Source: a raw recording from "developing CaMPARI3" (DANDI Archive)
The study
CaMPARI is a fluorescent calcium sensor that violet light converts permanently from green to red while calcium is high. It also dims reversibly on binding calcium, the opposite sign to GCaMP. CaMPARI1 and candidate variants were expressed in mice with viral vectors and compared by two-photon imaging of the living visual cortex.

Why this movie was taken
It is one recording of many in that comparison. Mouse phpV7-4 (P60) expresses CaMPARI1 variant 7 after retro-orbital injection of a PHP.N-capsid virus. Imaging is at 950 nm, 100 µm deep by the recording's name, during visual stimulation of unstored type and timing. Left: fluorescence; active neurons should darken. Right: same area, fall below each pixel's 85th percentile in this clip, in noise units (1 black, 10 white), so dimming is white. The clip covers 0 to 59.6 s in 150 frames, each averaging 12 raw frames (about 0.4 s), with smoothing in time and space. It is a crop of 172 of 512 pixels, enlarged 2-fold; scale not recorded. Crop and excerpt were placed using the authors' traces, so are not a random sample. Flickering mottle is noise; uncorrected movement, bleaching, stray light or vessel shadows may also show.

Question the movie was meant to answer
Does fluorescence change locally during the recording, and if so where, when and for how long?

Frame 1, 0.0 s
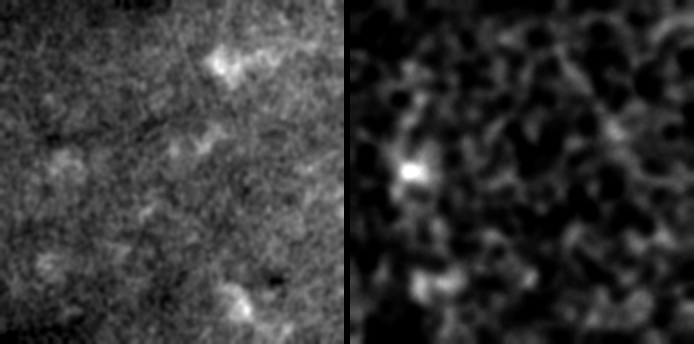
The tissue is superficial visual cortex, at a depth likely to hold layer 1 or upper layer 2/3, where scattered cell bodies sit in dense neuropil of dendrites and axons. Its cells make CaMPARI1 variant 7, in which calmodulin and a calmodulin-binding peptide are attached to a circularly permuted fluorescent protein. When a neuron fires, calcium enters mainly through voltage-gated channels, binds calmodulin and dims the protein. Pumps and exchangers then clear the calcium, and brightness returns. Permanent conversion to red would need violet light, so this clip probes only the reversible dimming during visual stimulation.

The sensor is unevenly distributed: a few brighter soma-sized patches, one with a process-like extension, stand out from diffuse neuropil. One faint patch, probably a cell body, is about 12% below its own bright level, with the strongest dimming signal in the field. That fits raised calcium in a neuron whose response began before the clip. Part of the fall is shared, because the neuropil is about 4% down and the two brightest cells 5 to 6%; only the excess is specific to this cell. A second, weaker patch below it, about 10% down, matches no clear soma and could be neuropil activity. Recovery of the first patch alone would support a calcium transient.

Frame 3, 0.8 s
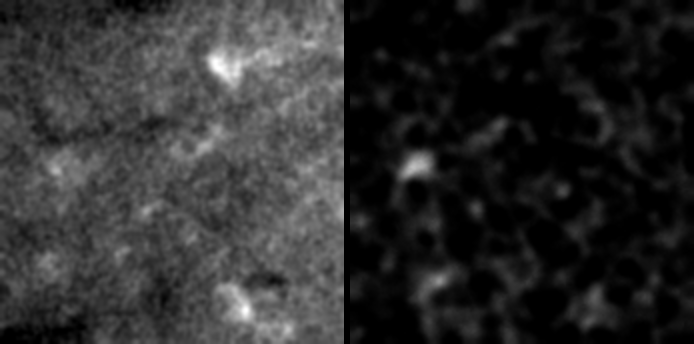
The dimmed patch, probably a neuron's cell body, has not yet begun a recovery of its own. It brightens from about 12% to 9% below its bright level over 0.8 s, but the neuropil brightens from 4% to 2% below over the same interval, so the cell's excess over its surroundings stays near 5 to 6%. Its calcium is therefore probably still raised, and the fading of its dimming signal is not evidence that pumps are clearing it.

The shared brightening suggests a common cause, such as a change in collected light, weak activity throughout the neuropil or a slight focus shift. The tissue does not move sideways by any appreciable amount. The upper bright cell recovers along with the neuropil, while the lower one stays about 6% down. The weaker area below the left cell recovers only slightly, from 10% to 8%, so it too may hold its own deficit. No new cell clearly dims.

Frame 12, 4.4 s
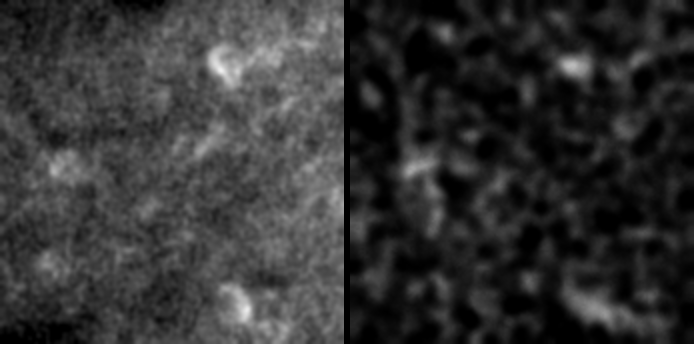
The probable neuron on the left loses most of its own dimming by 3.2 s, as expected if calcium is being pumped out and the sensor releases it. From 1.2 to 2.0 s its soma stays 7 to 9% down while the neuropil is within 2% of its bright level, so a shared loss of light cannot explain it. Its excess then falls from about 6% to 1% between 1.6 and 3.2 s. A cell-specific calcium transient lasting at least 2 to 3 s is the best reading, though its onset was missed.

A shared dimming follows. The neuropil falls from 1% to 4% below its bright level by 4.4 s, and all three cells reach about 8%, roughly twice as much. The upper bright cell starts first, at about 2.0 s, before the neuropil. The cells keep their profiles as they dim: the upper one was already a ring with a dim, probably nuclear centre, and centre and rim fade alike. That argues against a shift of the focal plane. Weak calcium entry shared across cells and neurites is possible; darkening of the whole field by blood would not by itself make the cells fall further than the neuropil.

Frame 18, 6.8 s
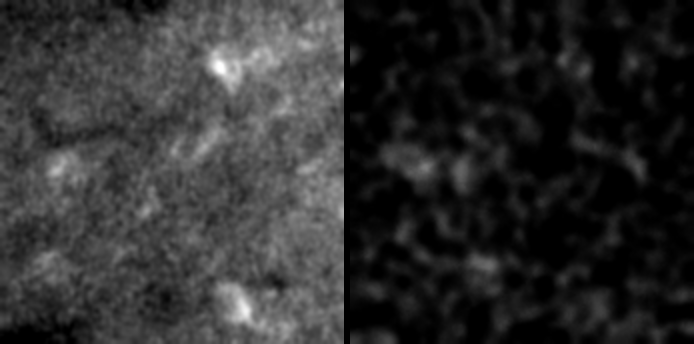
The cells and neuropil begin to brighten together, so the shared dimming is passing rather than one neuron recovering. It is deepest near 5.6 s, when the neuropil is about 4% down and the three cells 8 to 9%. By 6.8 s the neuropil is back to about 3% and the cells to 5 to 7%. Labelled structures lose light roughly in proportion to their brightness, which fits less light from the whole field or sensor dimming everywhere, better than a change in stray background light.

All three cells stay below what the neuropil alone would predict, by 2 to 4%. The left probable neuron keeps the largest total deficit at 6.8 s, strongest on its small bright spot but present across the soma, and weaker than at the start. A second, smaller calcium rise there is possible, but the other two cells behave similarly, so it is not specific to this neuron. The cells' profiles do not change measurably, so movement in depth is not needed to explain the recovery. No new cell shows a convincing calcium transient of its own.

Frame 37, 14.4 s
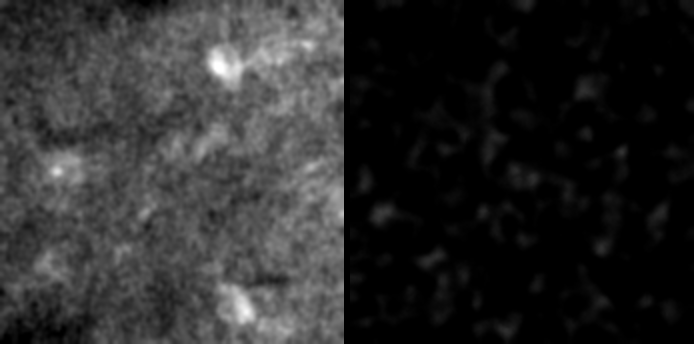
The tissue settles into a quiet, bright state, as expected if most labelled cells are near resting calcium and the focal plane is stable. The neuropil's weak dimming is within 1% of its bright level by 8.0 s and almost absent from 8.8 to 12.0 s, while both bright cells keep their shapes and the dark gap beside the lower one stays distinct.

The cells recover slightly after the neuropil. At 8.0 s the left probable neuron is still about 5% down and the lower bright cell about 4%, and both are back by 8.8 to 9.2 s. A lag of about a second would fit calcium clearance and slow release by the sensor, but it is weak and shared by two cells. The left soma then stays bright, with no second dimming.

Faint dimming returns at 12.8 to 14.4 s. One patch overlies the lower bright cell near 13.6 s, about 4% down against 1% in the neuropil, little above the noise; the rest shifts between frames. No cell shows a convincing calcium rise; with stimulus timing unknown, this silence says nothing about visual tuning.

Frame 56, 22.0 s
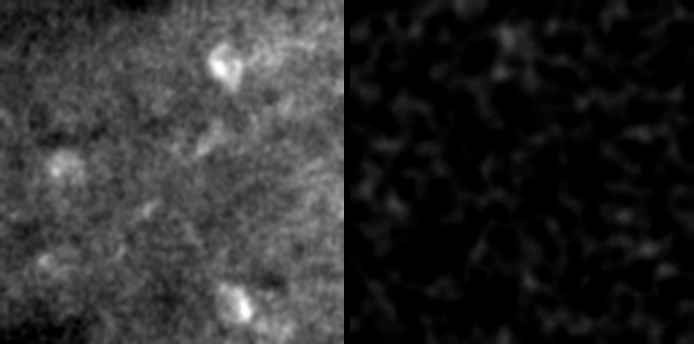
The labelled cells stay near resting calcium, with no convincing transient. Both bright cells keep their shapes and the dark gap beside the lower one persists, so the focal plane is roughly stable. The left probable neuron's texture flickers, with its small bright spot less distinct at 18.4 s, but it shows no soma-shaped deficit above its surroundings.

What changes is faint and shared: patchy dimming nearly vanishes at 16.8 s, spreads across the neuropil at 18.4 s, clears by 20.8 s and returns at 22.0 s. Its patches fall in different places each time, including neuropil beside the upper bright cell rather than on it, so they do not mark the same processes firing repeatedly. A small common brightness fluctuation, perhaps from stray stimulus light or slight movement, would push random noise past threshold everywhere at once. Weak synchronous neuropil activity cannot be excluded. This recurrence suggests the scatter I called noise at 13.2 to 14.4 s may also include a shared component.

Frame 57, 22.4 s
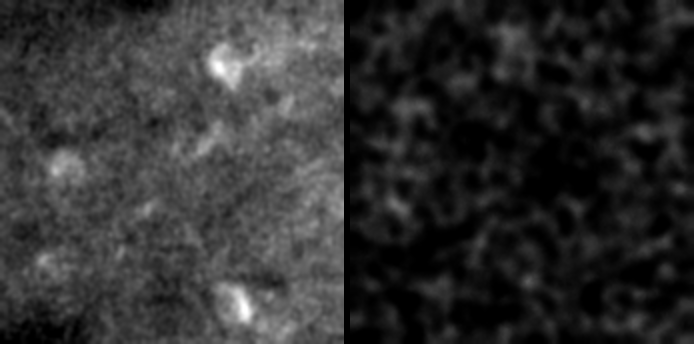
The neuropil dims further as a whole, continuing the shared change that returned at 22.0 s, while no neuron shows a calcium transient of its own. It reaches about 3% below its bright level within 0.4 s, and faint patches widen across much of the field. The left probable neuron falls by about 5% and the two brightest cells by 2 to 3%, no more than expected from the neuropil. Each cell therefore keeps almost its full contrast against its surroundings, unlike the left neuron's early deficit.

A common loss of light is the simplest reading, because brighter regions lose more and dark regions less. Stray light would instead change dark and bright regions alike. Blood can do this: in mouse visual cortex labelled with calcium-insensitive GFP, the apparent fluorescence of cells falls during drifting gratings [PMC12119086]. Weak synchronous neuropil activity would look similar and cannot be excluded. The cells show no measurable reshaping, so a depth shift is not supported. Patches that keep their places from 22.0 s may only be carried over by smoothing in time.

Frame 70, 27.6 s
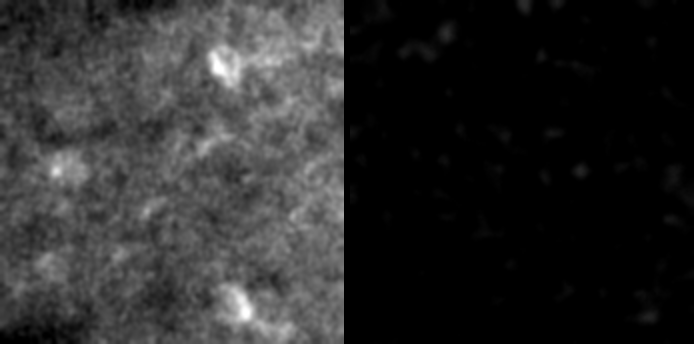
The neuropil returns to its bright state over about 5 s, with no convincing calcium transient in any single neuron. Its shared dimming is still widespread at 23.2 s, thins from 24.0 to 24.8 s and is almost gone by 27.6 s. Faint dimming touches the edges of the left probable neuron around 24.0 s, but is little stronger than patches elsewhere; its bright spot remains and no soma-wide deficit follows.

The upper bright cell is slightly slower, staying about 4% down near 26 s when the neuropil is within 1%. That could be a little residual calcium, but the lag is close to the noise. Both bright cells keep their profiles, and the dark gap beside the lower cell keeps its contrast, so the focal plane is roughly stable and a depth shift is a poor cause of the shared dimming. A slow change in collected light, perhaps as blood volume changes, or weak synchronous neuropil activity followed by calcium clearance, could explain the gradual recovery; without stimulus times these cannot be separated.

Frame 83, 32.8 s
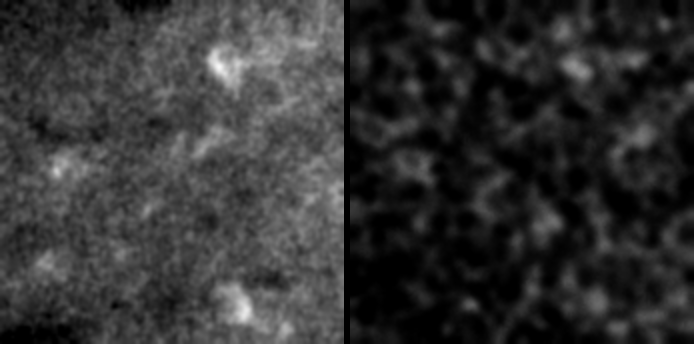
One patch of neuropil, above and to the left of the lower bright cell, dims alone, the most localized change since the left neuron's recovery. It appears at 30.0 s, is deepest at 30.8 s, about 10% down against 2% in the neuropil, and fades to about 5% by 32.0 s. It is compact and about soma-sized, so calcium may have risen in a weakly labelled cell body that blends into the neuropil. A common loss of light explains it poorly. With no visible soma, and a depth near the limit of chance excursions across the field, this is a candidate transient of about 1.5 s, not a secure one.

The neuropil, quiet through 29.2 s, dims weakly from 30.4 s, eases slightly at 32.0 s and is about 4% down at 32.8 s. The upper bright cell falls with it by about 7%, across both centre and rim, roughly 3% beyond what the neuropil predicts. That may be a weak response of this cell, as its profile does not change. The left neuron's 6% barely exceeds its surroundings, too little to call a second response.

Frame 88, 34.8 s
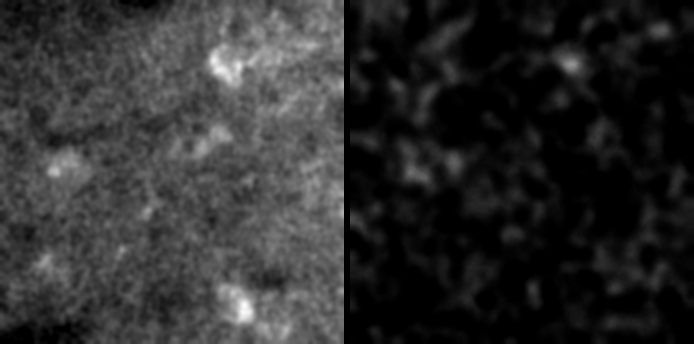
The neuropil's shared dimming peaks near 33.2 s at about 4% and eases to 2% by 34.4 s, leaving two cells with deficits that outlast it. The upper bright cell and the left probable neuron each reach about 8% at 33.2 s and are still about 6% down at 34.8 s. The upper cell leads, about 4% beyond what the neuropil predicts at 33.2 s, where the left neuron is only 1 to 2%. The left neuron's excess then grows slowly to about 3% as its surroundings recover. I judged its deficit at 32.8 s too small to call a response; this growth makes a second calcium rise possible.

The narrow V of dimming over the left soma at 34.0 s is mostly noise on a shallow deficit that covers spot, centre and rim. In the upper cell, centre and near rim fade alike, and its ring was present before, so exposure of a sensor-poor nucleus is not needed. Two cells dimming together could share synaptic drive or a change in arousal. The lower bright cell recovers with the neuropil and shows no deficit of its own.

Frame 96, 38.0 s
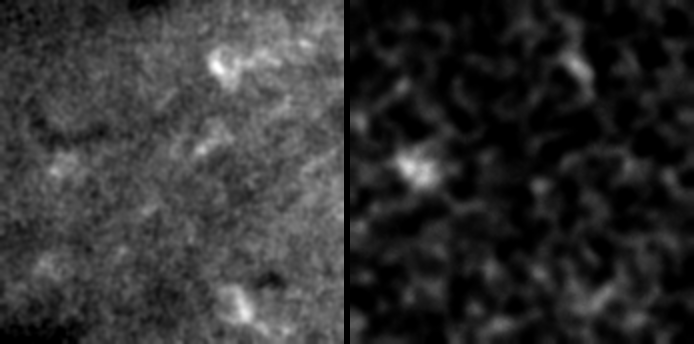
The left probable neuron now gives the clearest evidence for a calcium rise since the clip began. Its excess over the neuropil grows from about 3% at 34.8 s to 5% by 35.6 s and holds. At 36.0 to 36.8 s the soma is 7 to 8% down while the neuropil is only 2% and the upper bright cell has eased to 4%. The deficit then deepens to 11% at 38.0 s as the soma fades. Persistent firing, adding calcium faster than pumps remove it, would produce such a gradual build-up, and the quiet interval argues against a purely field-wide loss of light.

Part of the last step is shared, since the neuropil reaches 3% and both bright cells 6% by 38.0 s. The left neuron's bright spot, dim centre and rim all lose light together, and its outline does not change measurably, as expected if calcium rises throughout the cytoplasm. The tissue immediately around it is no dimmer than the rest of the neuropil, so a vessel's shadow is unlikely. A second transient is now the best reading, though without an insensitive reference it is not proved.

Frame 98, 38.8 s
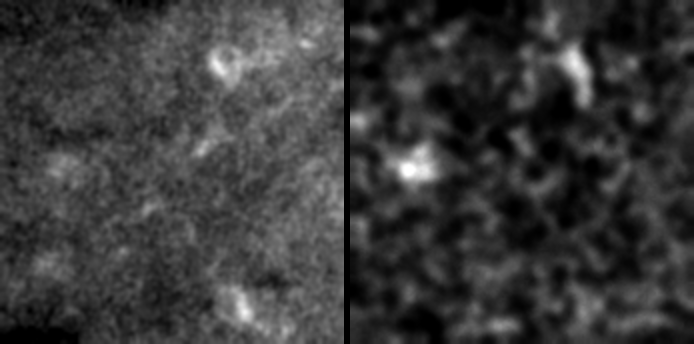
The left probable neuron keeps its raised-calcium deficit, but the further dimming in this interval is shared rather than its own. Its soma goes from 11% to 13% below its bright level as the neuropil goes from 3% to 5%, so its excess stays near 5%. Calcium there is probably being held up, not rising faster. The deficit covers the small bright spot, centre, upper side and lower side of the soma, as cytoplasmic calcium should, even though the display peaks on one side.

The upper bright cell gains most. It falls from 6% to 10%, and its excess over the neuropil grows from 3% to about 5%, across hollow centre, near rim and lower end. A calcium rise in this second cell is therefore possible. Its ring and the dark gap beside the lower cell keep their contrast within noise, so a shift in depth is not supported. The lower bright cell reaches 8%, only slightly beyond the neuropil. Cells and neurites dimming together could reflect a brief rise in cortical activity or arousal, with loss of light to blood adding a common part.

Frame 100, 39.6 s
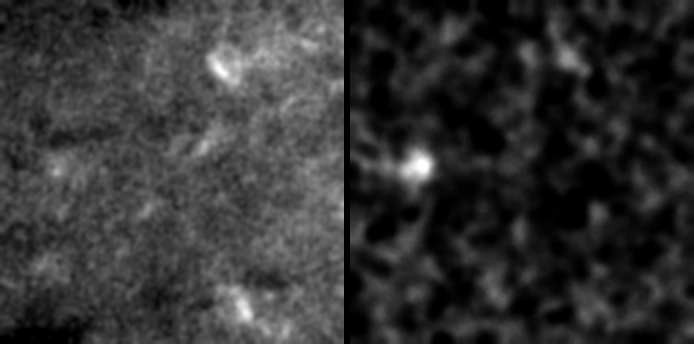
The left probable neuron stays strongly dimmed while the tissue around it recovers, the pattern expected if its calcium remains high after a shared disturbance passes. From 38.8 to 39.6 s the neuropil eases from 5% to 4% and the upper bright cell from 10% to 6%, but the left soma stays 12 to 13% down. Its excess over the neuropil grows to more than 6%, by far the strongest in the field. A field-wide loss of light cannot explain that, so a second transient gains support.

The deficit still covers the whole soma. Its bright spot is about 15% down, its centre 14%, and its upper and lower sides 10 to 12%, so it is not one-sided, and the compact core in the dimming signal marks where the noise is lowest or the fall slightly greater. The cell loses about 30% of its contrast against the neuropil without changing its outline. Defocus strong enough to do that would be expected to blur the soma and the fine neurites nearby, and neither shows it. The sensor's slow release of calcium could also help to hold the deficit, since CaMPARI1 unbinds calcium slowly [PMC6202339].

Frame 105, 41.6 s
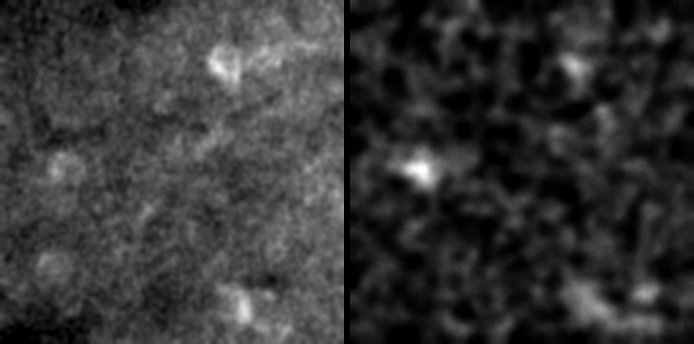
The left probable neuron stays dimmed, with a small pause, so its calcium probably remains raised. Its soma eases from 12% to 10% below its bright level by 40.8 s, together with the neuropil, and returns to about 11% at 41.6 s as the neuropil dims again. Bright spot, centre and rim are all down, by 9 to 14%, so the fall is not confined to a hollow centre. A cytoplasmic calcium rise predicts this; exposure of a sensor-poor nucleus would leave the rim bright. The ring seen at 41.6 s does not exceed the noise in this faint soma, and neither does the faint ring below it.

The other cells dim again too. The upper bright cell goes from 6% to 8% and the lower one from 6% to 9% by 41.6 s, each more than the neuropil's 4%, with profiles unchanged. Synchronous calcium entry in several cells is possible.

The patch of neuropil that dimmed alone at 30.8 s dims again, to about 9% at 40.4 s against 4% around it. A repeat at the same place slightly favours a weakly labelled active cell.

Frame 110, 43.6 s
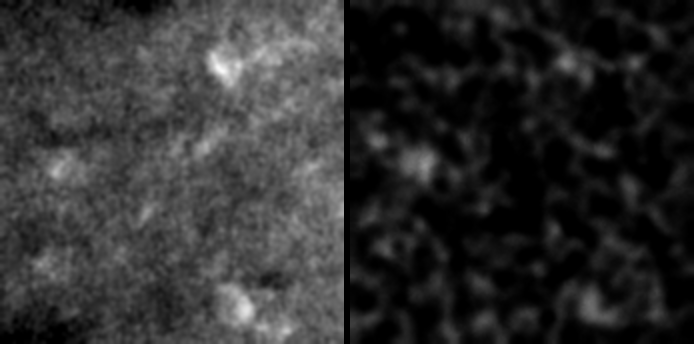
The three labelled cells and the neuropil brighten together, as a shared episode of dimming passes. They are lowest near 42.0 s, when the left probable neuron is about 12% down, the upper and lower bright cells 9% and the neuropil nearly 5%. By 43.6 s the left neuron is at 8%, the other two at 6% and the neuropil at 3%. A fall in calcium across several cells and neurites could do this, as could more light reaching the detector from the whole field, but the latter alone would not make the cells recover more than the neuropil.

The left neuron is again slower. Its deficit stays near 12% through 42.8 s before fading, and at 43.6 s it is still about 4% beyond what the neuropil predicts, over bright spot, centre and rim alike. Residual calcium being cleared, or slow release by the sensor, explains that better than incomplete refocusing, because the soma's outline and the profiles of both bright cells stay the same within noise. Its recovery is therefore partial, and the second transient has not ended.

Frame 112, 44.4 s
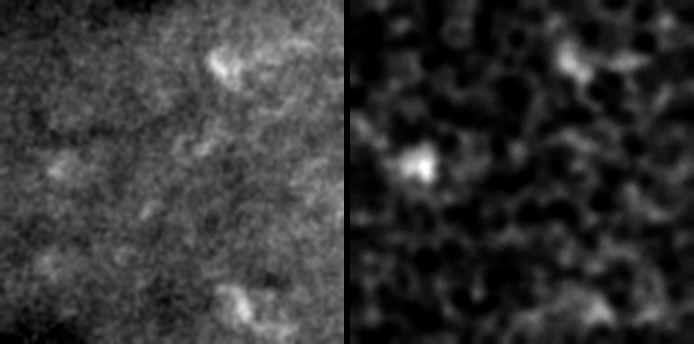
The left probable neuron dims again before its earlier deficit has cleared, so calcium is probably rising anew on top of a raised level. Its soma falls from 8% to 12% below its bright level within 0.8 s, mostly in the last 0.4 s, and is again the strongest deficit in the field. Bright spot, centre and rim all fall, the centre slightly more. The recovery I noted at 43.6 s was therefore only a pause.

The step is not unique to this neuron. The upper bright cell falls from 6% to 9% over the same time, in both its soma and the process leaving it, as would be expected if calcium entered soma and dendrite together. The lower bright cell goes from 6% to 8%, and the neuropil only from 3% to 4%. Both the left and upper cells therefore outrun their surroundings. A common input or a change in arousal could recruit several cells at once. A repeated movement would be an alternative, but the cells' outlines match their bright profiles within noise and nothing shifts sideways appreciably, so it lacks direct support.

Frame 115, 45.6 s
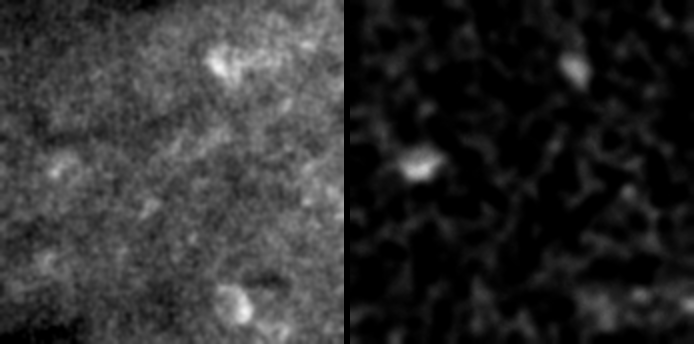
The left probable neuron and the upper bright cell stay dimmed as the neuropil recovers, so a field-wide loss of light cannot explain their remaining deficits. Both peak at 44.8 s, the left soma about 14% down and the upper one 10%, against 4% in the neuropil; the two have then lost about 35% and 25% of their contrast against it. By 45.6 s the neuropil is within 3% of its bright level, while the left neuron is still 10% down and the upper cell 7%. That lag fits calcium being cleared, and the sensor releasing it, after a shared burst of entry.

In both cells the deficit spans the soma. The left neuron's bright spot is still about 13% down at 45.2 to 45.6 s, much like its centre, and its upper arc about 10%, as a cytoplasmic calcium rise predicts. The upper cell's centre, rim and tail all fade. Neither cell changes outline beyond noise, which weakens movement as the cause. The process of the upper cell recovers faster than its soma. The lower bright cell eases to 6%, close to what the neuropil explains.

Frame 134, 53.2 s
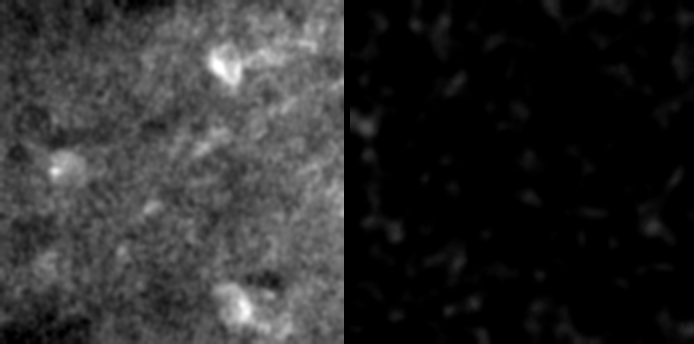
The left probable neuron finally returns to its bright state, as expected if calcium is cleared and the sensor lets it go. Its deficit falls from 10% to 6% by 46.8 s, then holds near 5% until 48.0 s while the neuropil is within 1% of its bright level, and it is gone by 49.2 to 50.0 s. The upper bright cell recovers more quickly, to 3% by 46.8 s. The left cell's slower tail favours residual calcium or slow unbinding over a shared cause.

The lower bright cell then dims alone, the clearest brief local change of the interval. It begins at about 48.4 s, is about 9% down at 49.2 s while the neuropil is only 2%, and is back to within 2% by 50.8 s. Its bright edge and dim interior fade alike, so it loses about 20% of its contrast without reshaping, as the left and upper cells are recovering or already bright. A calcium transient of about 2 s in this cell is a good reading, though seen once.

From 51 to 53 s all three cells are bright. The dark round profiles beside the left soma at 53.2 s are no darker than ordinary mottle.

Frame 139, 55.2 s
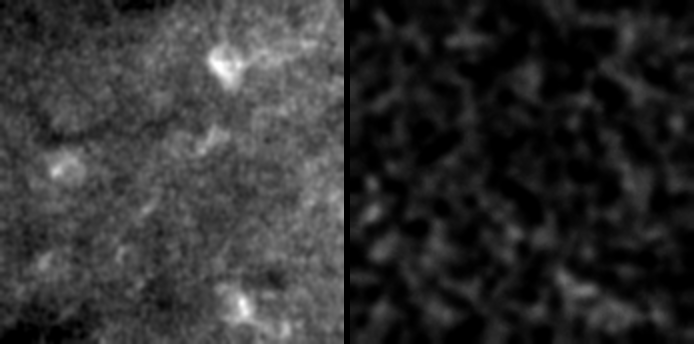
The neuropil dims as a whole again, from near its bright level at 53.2 s to almost 4% down at 55.2 s, without recruiting the two cells that dimmed most earlier. The left probable neuron falls by only about 3% and the upper bright cell hardly at all, so their calcium probably stays near rest. This separates the shared dimming from their earlier deficits: an equal fall in the neuropil around 38 to 45 s came with falls of 10 to 14% in the left soma.

The lower bright cell is the exception. It dims from about 54.0 s, reaching about 6% at 54.8 to 55.2 s, with patches at its upper edge and in the adjacent tissue. That is about 3% more than the neuropil predicts, so slight calcium entry is possible but not secure. The apparent narrowing of the cell and fading of the dark gap beside it do not exceed the noise, so a shift in depth is not supported.

Weak synchronous neuropil activity, or a common loss of light to blood, could produce the field-wide part.

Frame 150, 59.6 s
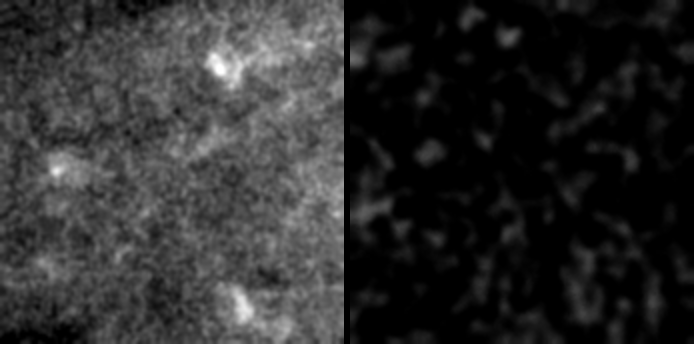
The labelled cells end the clip mostly near their bright state, with no secure new calcium transient. The neuropil's shared dimming is widest near 55.6 s, at about 4%, thins by 56.8 s and leaves a residue of about 2% to the end, as scatter that shifts between frames.

The lower bright cell does not recover with it. It stays 5 to 6% below its bright level from 55.2 to 59.6 s, about 3 to 4% more than the neuropil predicts, spread over its edge, interior and sides. A small, lasting rise in calcium could do this, but so could slow bleaching or drift in one bright cell, and the deficit is much weaker than its brief dimming at 49.2 s.

The left probable neuron and the upper bright cell follow the neuropil closely; a faint patch at the left soma's edge at 59.6 s is no stronger than others. The left neuron's earlier episodes, at the start and from about 35 to 48 s, remain the best local candidates for calcium responses, because its whole soma dimmed without changing shape while the surrounding tissue dimmed far less.

